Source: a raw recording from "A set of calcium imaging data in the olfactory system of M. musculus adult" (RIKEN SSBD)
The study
In vivo two-photon GCaMP imaging of the adult mouse olfactory system (sensory neuron cell bodies, their axon terminals in glomeruli, and mitral/tufted cells), comparing activity during nasal airflow and during odors.

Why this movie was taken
It is one of a series of short scans of the dorsal olfactory bulb in a living, anesthetized mouse, recording ongoing activity with no odor listed. The indicator is GCaMP3 (brighter when calcium rises), in mitral/tufted cell dendrites in glomeruli. Narrow strips are scanned fast so that single sniff cycles can be followed. Both panels show the same 509 x 64 µm strip, 0.66 µm per pixel (enlarged 3x). Top: fluorescence in gray, fixed contrast, lightly smoothed. Bottom: dF/F against the mean of the whole movie, 5 µm blur; black no change, red +12%, yellow +32%, white +60% or more, blue -10%, cyan -20%. Because the reference is the movie's own mean, blue means below average, not necessarily inhibition. 120 frames, 0.069 s apart, 0.0 to 8.2 s. No motion or bleaching correction, so movement or slow drift can also appear as colour. Sniff times and the airflow condition are not given. No structure is labelled.

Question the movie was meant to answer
Without a listed odor, does the dendritic calcium signal change over time, and if so, where and with what timing?

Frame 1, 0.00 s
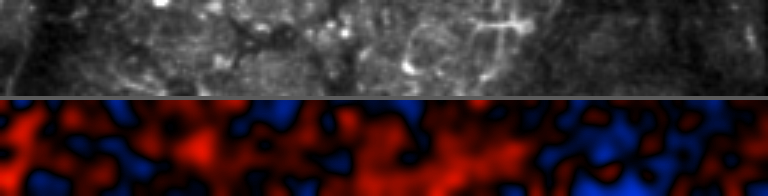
Mitral and tufted cells, the output neurons of the olfactory bulb, are being imaged here where they receive their input. Each principal mitral or tufted cell typically sends an apical dendrite into one glomerulus, and its tuft is excited there by the axons of sensory neurons sharing one odorant receptor. Periglomerular and short-axon cells shape that drive. GCaMP3 reports the calcium that enters these dendrites during synaptic input and spiking, though it is slow enough to blur individual spikes. The resting fluorescence shows rounded patches of felt-like neuropil, probably neighbouring glomeruli, separated by darker gaps, with bright branching processes that are probably dendrites crossing the tissue.

Other work shows that nasal airflow alone can drive some sensory neurons, partly because they are mechanosensitive, so glomeruli can follow breathing without an added odor [PMC7378796]. The scan tests whether these dendrites fluctuate, and whether they do so together or glomerulus by glomerulus.

At the start, calcium is only slightly above the movie mean, about 3 to 5% on average and up to 10% in spots, in much of the brighter neuropil, including around the branching processes, while the dim neuropil beside them sits slightly below it. This could be the tail of an earlier activation, but noise, slow drift or movement could give the same pattern, and one frame cannot decide.

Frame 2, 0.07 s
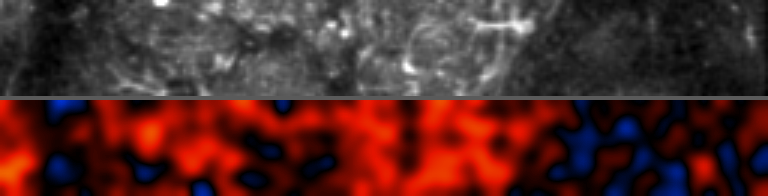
Calcium appears to be rising in the mitral/tufted dendrites across much of the brighter neuropil, which would fit the onset of shared excitatory drive. In one 69 ms step, the neuropil around the looping process next to the branches goes from about 4 to 10% above the movie mean on average, and the large patch on the other side of the dark central gap rises with it, from about 3 to 8%. The rounded patch beside the gap and the neuropil near the fine branched processes have barely moved, and the dim neuropil beyond the branching processes stays near its mean, so a uniform brightness change is unlikely.

A continuing rise weakens my earlier suggestion that the first frame caught the tail of an activation. Several patches rising together would suit sensory axons driven by one inhalation, with periglomerular and tufted cell circuits spreading or sharpening that drive, but no sniff record confirms this. The processes stay in place, arguing against a large sideways shift, though a small focus change or noise remains possible until the rise continues or decays.

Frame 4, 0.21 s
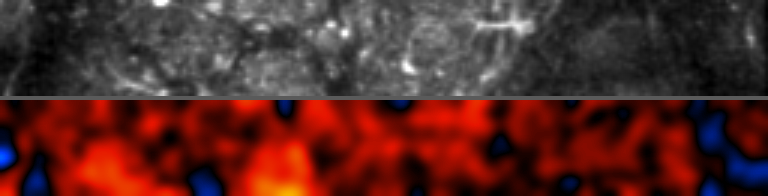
The shared calcium rise crests at 0.14 s and then splits, with some mitral/tufted dendrites holding their signal while others lose it. At 0.14 s nearly all the bright neuropil is about 9 to 12% above its mean, and the rounded patch beside the dark gap, barely above its mean one frame earlier, has jumped to about 12%. By 0.21 s the neuropil around the looping process eases to about 6% and the thick branches to 4%, but the rounded patch climbs to about 14%, with over 20% at the edge of the strip, and the neuropil near the fine branched processes reaches about 11%.

A common rise followed by different time courses would fit one inhalation exciting several glomeruli, with sensory axons of different receptor types driving their own glomerulus with different strength or delay, and local inhibition perhaps trimming some responses. The dim neuropil beyond the branches is also a few percent up, though close to the noise. A small tilt or focus change could still contribute, although the processes remain in place.

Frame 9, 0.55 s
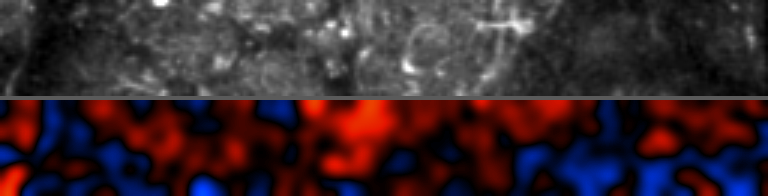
The mitral/tufted tuft in the rounded patch completes a brief calcium transient while a second, weaker shared rise passes through other dendrites. The patch peaks about 17% above the movie mean on average at 0.28 s, with about 25% in its most active part, then falls through 11% and 5% to near its mean by 0.55 s. The neuropil near the fine branched processes stays near 8 to 10% until 0.41 s and is back at its mean by 0.55 s. Across the gap, the neuropil beside the bright puncta dips to about 2% at 0.28 s, climbs to about 11% at 0.48 s, and holds near 9%; the loop neuropil and the large patch crest weakly with it, 0.34 s after the first common crest.

Different peak times in adjacent patches favour separate glomerular drive, perhaps from sensory axons with different airflow sensitivity or delay. Once axonal glutamate release wanes, dendrites would clear calcium by pumping and buffering, and periglomerular inhibition might shorten the response. GCaMP3 decays in about 0.2 s in beating heart cells [PMC4630588], so the roughly 0.3 s fall is brisk but possible; noise or a slight focus shift may sharpen it. Two crests cannot establish a sniff rhythm.

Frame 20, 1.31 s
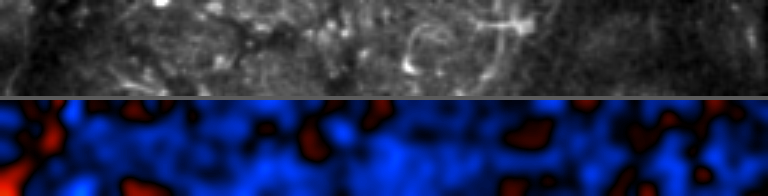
Mitral/tufted dendrites now rise and fall together at a breathing-like pace, on a baseline that is sinking. After the crests at 0.14 and 0.48 s, the bright neuropil crests again at 0.76 and 1.17 s: the neuropil beside the bright puncta reaches about 11% and then 7% above the movie mean, the loop neuropil about 6% and then 4%, with both below the mean in between. These intervals of 0.28 to 0.41 s, about three per second, match the 2 to 4 Hz breathing of anesthetized rodents, in which mitral and tufted cells lock to the sniff even without odor [PMC7378796]. Airflow-driven sensory input is therefore a good candidate, but breathing movement would keep the same time.

By 1.31 s nearly the whole strip is below its mean, about 5% in the loop neuropil. That fall takes 0.14 s, quick for GCaMP3, so movement or noise may steepen it. The structures hold their sideways position to within about 0.2 µm, but depth is not recorded. Other scans of this series also start high and sink, so bleaching or settling may be part of the early decline. Below-mean signal here is not evidence of inhibition.

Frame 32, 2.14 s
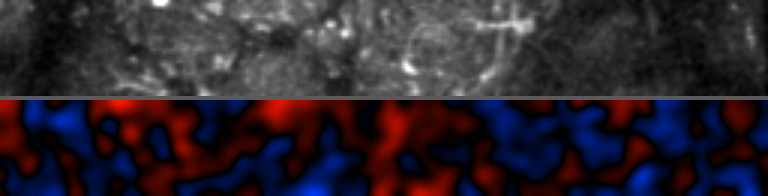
Mitral/tufted dendrites stay mostly in a low-calcium phase until about 1.72 s, while one local site breaks from it. At the strip edge beside the dark central gap, calcium rises above the movie mean from 1.45 s and climbs in steps, about 7% at 1.52 s and 16% at 1.86 s, with just over 20% in its most active part, then eases to about 6 to 7% by 2.14 s. The rounded patch across the gap joins briefly, reaching about 7% at 1.93 s and losing it by 2.00 s. A stepwise local rise while most neighbours stay low is hard to get from whole-field movement, so sensory input to part of one or two glomeruli is plausible, with calcium summing over successive volleys.

Beneath this, the strip keeps its small common oscillation: faint crests at 1.45, 1.79 and 2.14 s continue the spacing of about 0.34 s. The last brings much of the bright neuropil only about 2% above its mean, while the branches and the dim neuropil stay slightly below. The slow low phase must have another cause, such as weaker input in these cycles or slower drift.

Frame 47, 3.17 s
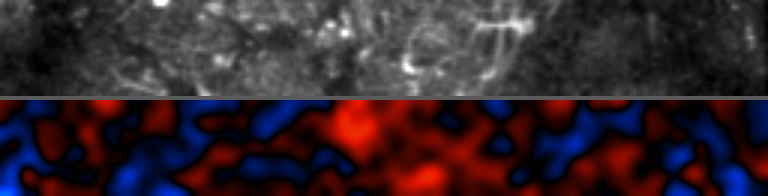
Mitral/tufted dendrites on the loop side of the gap respond in a series of short calcium rises that keep the breathing-like spacing. After a low of about 4 to 5% below the movie mean at 2.27 to 2.34 s, the neuropil around the loop and puncta rises to about 5 to 7% above it at 2.55 s, while the large patch on the opposite side of the gap stays low. The neuropil beside the bright puncta then jumps from about 2% to 10% at 2.83 s, briefly joined by the large patch, fades to about 1% by 3.03 s, and returns to about 9% at 3.17 s, with the loop neuropil at about 5%. The rounded patch instead reaches its small maxima, about 5%, at 2.69 and 3.03 s, when the puncta neuropil is low.

Rises about 0.3 s apart that differ in size and phase between patches suit repeated airflow-driven volleys reaching glomeruli with different strength or delay. Losing the signal within 0.2 s is possible for GCaMP3 but fast, and breathing-related tilt would share this rhythm, so neither a calcium nor a movement origin is proven.

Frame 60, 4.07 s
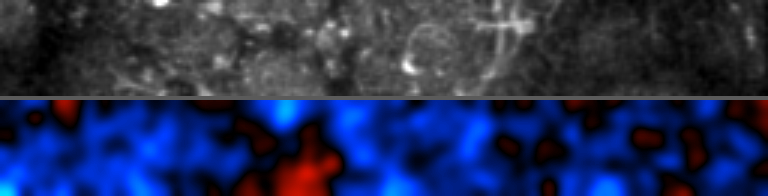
Mitral/tufted dendrites around the loop complete another shared rise, and then one probable tuft stays active while the wider neuropil sinks. The loop neuropil reaches about 6% above its mean at 3.24 s, with the neuropil beside the puncta alongside, and both are at or below it by 3.38 to 3.45 s. Smaller common crests follow near 3.51 and 3.86 s, keeping the spacing of about 0.34 s.

The rounded patch across the gap goes from about 6% below its mean at 3.58 s to 7% above at 3.79 s, with about 13% in its most active part, and remains about 3 to 6% up through 4.07 s. Sensory input to that glomerulus is plausible, since it starts to rise in the trough at 3.72 s and stays elevated as its neighbours fall.

By 4.07 s the loop neuropil and the large patch are about 6% low and the strip edge by the gap about 11% low. The branching processes dim along with the neuropil around them and stay in place, which gives no sign of refocusing, although a small depth shift with breathing cannot be excluded. This broad drop resembles the one at 1.31 s and is not evidence of inhibition.

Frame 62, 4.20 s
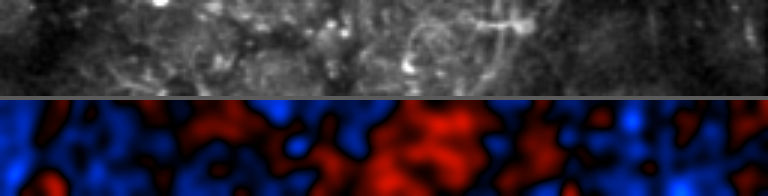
The mitral/tufted dendrites between the dark gap and the branching processes now show a rise in calcium signal, just as the neighbouring tuft loses its own. The neuropil around the looping process goes from about 6% below its mean at 4.07 s to about 5% above it at 4.20 s, with 10% in its most active parts. The rounded patch that was high falls to near its mean, and the dim neuropil beyond the processes stays slightly low.

A rise largely confined to one territory about 90 µm wide, the size of a glomerulus, would fit a volley of sensory input, and GCaMP3 can brighten this quickly. It comes 0.34 s after the last common crest, so the volley probably belongs to the same breathing-like cycle, answered strongly here and weakly elsewhere. The signal appears first along one strip edge at 4.13 s and fills the width one frame later. That need not be spread through the dendrites: if that edge is scanned last, a simultaneous onset midway through the frame would look the same.

A breathing-related focus shift remains possible, but the branches beside the loop change much less than its neuropil.

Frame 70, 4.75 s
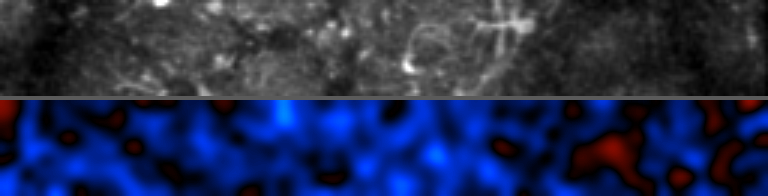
The mitral/tufted dendrites around the looping process respond twice and then lose their calcium signal together with most of the strip. The first rise fades from about 5% above the mean at 4.20 s to 1 to 2% at 4.34 and 4.41 s; a second reaches about 5% at 4.55 s, 0.34 s after the first, when much other neuropil is also slightly above its mean. What looks like one sustained response is therefore better read as two volleys one breathing-like cycle apart, with incomplete calcium clearance between them.

The ending is abrupt and shared. The loop neuropil is about 3% below its mean by 4.69 s and 6% below by 4.75 s, and the large patch, the puncta neuropil and the branches drop with it, while the dim neuropil changes little. A common trough is expected once each volley ends, but this one is as deep as that at 4.07 s and quick for GCaMP3. The loop and branches stand out more at 4.75 s mainly because the neuropil behind them has dimmed, so they do not by themselves show a return to one focal plane. Movement in depth may still add to these broad drops.

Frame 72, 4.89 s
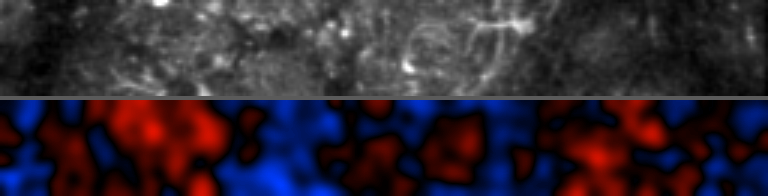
Mitral/tufted dendrites stay in the low phase for one more frame, then the calcium signal rises abruptly in some neuropil regions but not others. At 4.82 s most of the bright neuropil is still about 4 to 8% below its mean. By 4.89 s the large patch on the far side of the dark gap from the loop has gone to about 6% above it, over 10% in spots. The dim neuropil beyond the branching processes reaches about 2%, and the neuropil around the loop only its mean. The rounded patch beside the gap stays about 5% low, so this is not a uniform brightness change.

The rise arrives 0.34 s after the crest at 4.55 s, on the next beat of the breathing-like rhythm, but this time the large patch answers most strongly and the loop hardly at all. Synchronous sensory input, perhaps from an inhalation, could excite several glomeruli this fast and leave less responsive ones behind, with the responding glomerulus varying from breath to breath. The tissue does not shift sideways, although a change in depth cannot be excluded. Whether the rise persists will be informative.

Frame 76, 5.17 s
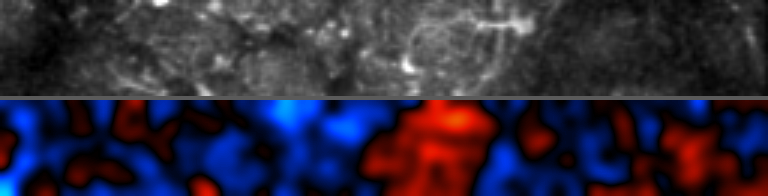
The mitral/tufted dendrites around the looping process enter another clear calcium rise, this time with little company from their neighbours. Their neuropil is just below its mean at 5.03 s, about 2% above it at 5.10 s, and 6% above across the strip's width by 5.17 s, with about 13% in its most active part. It occupies nearly the same territory as the rise at 4.20 s, so repeated sensory input to one probable glomerulus is plausible. The other dendrites were on average at a low point, so this rise falls off the common beat.

The large patch across the gap, high at 4.89 s, instead declines stepwise to around or below its mean by 5.17 s. That more gradual fall suits calcium clearance better than the abrupt drops seen before, and the offset timing argues against one shared volley.

Neuropil near the bright puncta sinks to about 7% below its mean, more in places, as the loop brightens. Lateral inhibition could contribute, but weaker input there or a small tilt would look the same.

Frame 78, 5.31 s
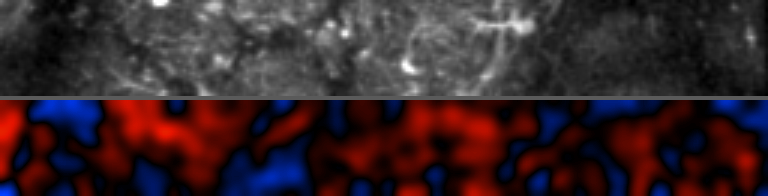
Mitral/tufted dendrites around the looping process are losing their calcium signal while the tuft across the dark gap regains some. The loop neuropil eases from about 6% above its mean to 5% at 5.24 s and 3%, patchily, by 5.31 s. This graded decline suits fading sensory input and calcium clearance better than the abrupt collapse near 4.69 s.

The large patch across the gap goes from around its mean to about 6%, roughly 0.4 s after its last high and so probably on the next beat of the common rhythm. The branches also edge up by about 3%. The rounded patch beside the gap again stays slightly low, so sensory drive may differ between glomeruli.

Neuropil near the bright puncta recovers from about 7% below its mean to about its mean as the loop weakens. Waning lateral inhibition could do this, but the same common beat lifting the puncta neuropil is a simpler reading, and a small depth change cannot be excluded.

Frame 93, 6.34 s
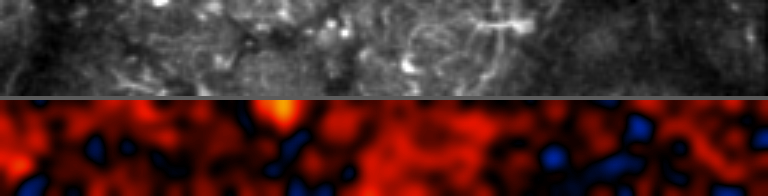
The mitral/tufted dendrites around the looping process sink into a longer low and then enter one of their strongest calcium rises. First the common beat continues: after the crest at 5.31 s the strip dips, and at 5.65 s the loop neuropil, puncta neuropil and branches are together about 4 to 5% above their means. That brief rise keeps the 0.34 s spacing, so it is a beat of the breathing-like rhythm rather than isolated noise. The next beat is barely visible, and from 5.79 to 6.13 s the loop stays about 2 to 5% low, with the puncta neuropil reaching 9% low.

The loop neuropil then climbs to about 3% at 6.20 s and 7% at 6.27 and 6.34 s, with about 13% in its most active part, ending sharply at the branching processes. Much other bright neuropil joins by 6.34 s. A skipped or shallow breath followed by a fuller one could give a weak beat and then a strong shared one, although tissue movement would follow breathing too.

The strip edge beside the dark gap, active near 1.86 s, builds from about 4% at 6.20 s to 16% at 6.34 s, with about 25% at its most active point, which suits local input accumulating calcium.

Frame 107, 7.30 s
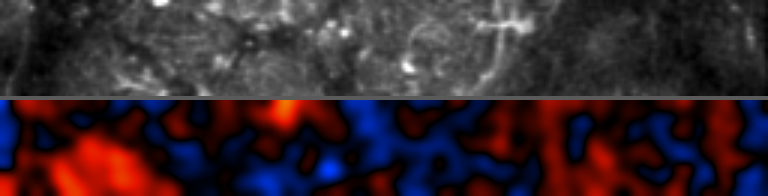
The mitral/tufted dendrites around the looping process drop out while other tufts stay active. The loop neuropil shows only faint beats, about 1 to 2% above its mean near 6.68 and 6.89 s, then falls to about 7% below by 7.17 s across much of its territory. Weaker sensory drive to this glomerulus or local inhibition could do this while others respond, and the movie cannot tell them apart.

The tuft at the strip edge beside the dark gap behaves differently. It stays about 10 to 17% above its mean from 6.34 to 6.96 s, up to 30% at its most active point, and pulses on this plateau, with maxima at 6.34, 6.68 and 6.96 s and a weaker one from 7.30 s. Volleys about 0.3 s apart, each arriving before calcium from the last has cleared, would give such a pulsing plateau. The adjoining rounded patch sits slightly low.

Across the gap from the loop, the neuropil near the fine branched processes rises briefly to about 9% at 6.55 s, then again from slightly low at 6.82 s to about 9% at 7.24 and 7.30 s, about 15% at its most active. This local rise suits calcium entering one probable glomerulus independently of the loop.

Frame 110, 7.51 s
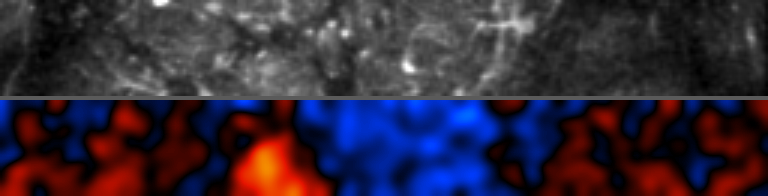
Calcium builds in the mitral/tufted tuft of the rounded patch beside the dark gap while the loop territory sinks further. The patch goes from about 3% below its mean at 7.30 s to 5% above at 7.37 s, 10% at 7.44 s and 13% at 7.51 s, with over 20% in its most active part. Its neuropil also brightens in the raw fluorescence. A graded rise within one rounded boundary suits sensory input depolarizing one probable glomerulus. The adjacent strip-edge signal fades to about 1%, so the two sites probably do not share a single drive.

Near the fine branched processes, calcium stays at about 9% until 7.37 s and then eases to about 5%, consistent with clearance after a response. This neuropil and the rounded patch were also high together from 0.14 to 0.41 s, again with the rounded patch peaking later, so the two may share an irregular input that is separate from the breathing-like beat.

The loop neuropil changes from about 1% to 7% below its mean, most steeply in the last step, ending near the branching processes. Periglomerular or short-axon inhibition of neighbours is conceivable, but weaker input would look the same.

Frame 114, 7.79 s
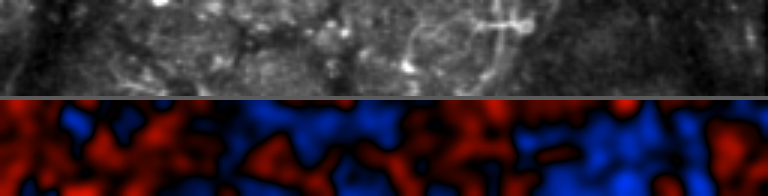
The mitral/tufted dendrites around the looping process recover from their low and enter a brief calcium rise, while the tuft of the rounded patch winds down. The patch eases from about 13% above its mean to 9%, 8%, 6% and then 1% by 7.79 s. That graded decline over about 0.3 s after a graded rise suits a short volley of sensory input followed by calcium clearance, at a pace GCaMP3 can follow.

The loop territory goes from about 7% below its mean to 4% above at 7.65 s and 6% at 7.72 s, with the large patch and the branches rising beside it, then fades to about 1%. The same strip edge leads as at 4.13 s. In the shared beat, one side of the strip leads the other by nearly the time needed to scan between them, which supports scan order over spread through the dendrites. This crest comes about 0.34 s after a weaker common one at 7.37 s, so it is the next beat of the breathing-like rhythm. The dim neuropil beyond the branching processes does not join, arguing against a uniform brightness change, although a small depth shift could still contribute.

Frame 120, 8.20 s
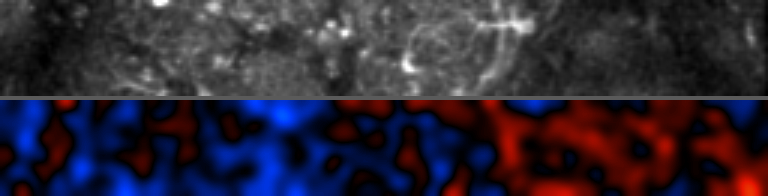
The mitral/tufted dendrites around the looping process enter another rise, and the dim neuropil beyond the branching processes then brightens as well. The loop territory is about 1% below its mean at 7.85 s, reaches about 3 to 4% above from 7.92 to 8.06 s, then fades to its mean by 8.20 s. The dim neuropil, about 2% low until 7.92 s, rises to about 5% on average by 8.06 s, up to 14% in places, and eases to about 3%. The branches crest at the same time, at about 6%. Staggered sensory input to separate glomeruli would fit, with calcium clearance following, but a small tilt could cross both regions.

This shared crest comes about 0.34 s after the previous one, so it continues the rhythm of about three beats per second seen through the recording rather than breaking it. As the movie ends, most neuropil away from the branches is at or below its mean. The recording therefore supports a common breathing-rate oscillation with local transients on top of it, both probably partly calcium. Coupling to the sniff is likely from the rate but remains unproven without breathing and depth-motion records.

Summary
Mitral and tufted cells receive olfactory nerve input on dendritic tufts inside glomeruli, where local interneurons shape it. GCaMP3 reports calcium entering those dendrites, and airflow alone is known to drive some sensory neurons. Here the signal fluctuated throughout, mostly within about 10% of the movie mean when averaged over a territory, with 20 to 30% in the most active spots. Two kinds of change overlapped. Most of the bright neuropil rose and fell together about 2.9 times per second, from the first strong crest at 0.14 s to the last at 8.06 s, most strongly around the looping process and the bright puncta. On top of this came local events: the rounded patch (peaks at 0.28 and 7.51 s), the neuropil near the fine branched processes (0.14 to 0.41 and 7.24 to 7.37 s), the strip edge beside the gap (1.45 to 2.14 and 6.34 to 7.37 s), the large patch (4.89 and 5.31 s), and the loop when its neighbours were low (5.17 s). The strip was high in the first half second, lowest at 1.31, 1.72, 4.07 and 4.75 s. The shared beat and the local transients are probably partly calcium, but depth movement was not recorded.

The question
Largely answered for timing, partly for cause. The dendritic signal changes without a listed odor, both as a shared rhythm and locally. Crests lay 0.28 to 0.41 s apart, apart from one faint cycle near 6.0 s, and two other strips of the series show the same 2.9 Hz rate although they were scanned at a different frame rate, so it is not a sampling artefact. Anesthetized rodents breathe at 2 to 4 Hz, and their mitral and tufted cells lock to the sniff without odor [PMC7378796]; breathing is the likely source. The loop rises at 4.20, 5.17 and 6.27 s, about 1 s apart, are roughly three of these cycles rather than a separate slow rhythm. Sideways movement was under 0.2 µm and the branches dimmed with their neuropil, but a breathing-linked depth shift would share the rhythm, so sniff-driven calcium is likely and not proven.

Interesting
1. The shared beat is strong in the loop and puncta territories and nearly absent in the rounded patch, and in the other two strips different territories beat at different phases. Glomeruli may differ in airflow sensitivity. Confidence is high for the rhythm, moderate for a neural cause. Record respiration with a calcium-insensitive red marker, and compare airflow on with the naris blocked.

2. The gap-edge site stayed about 10 to 17% high for about 0.6 s, and pulsed at about the common spacing (6.34, 6.68 and 6.96 s). It may be part of a tuft whose calcium sums over successive breaths. Confidence is low to moderate, because the site is cut off by the strip edge. Rescan it in full, and vary the breathing rate.

3. The rounded patch and the neuropil near the fine branched processes were active together twice, about 7 s apart, with the rounded patch peaking later both times, and neither followed the common beat. They may share an occasional input, such as a trace ambient odor or centrifugal drive. Confidence is low, with only two events. Record for longer in filtered air, and map glomerular borders with odor responses.

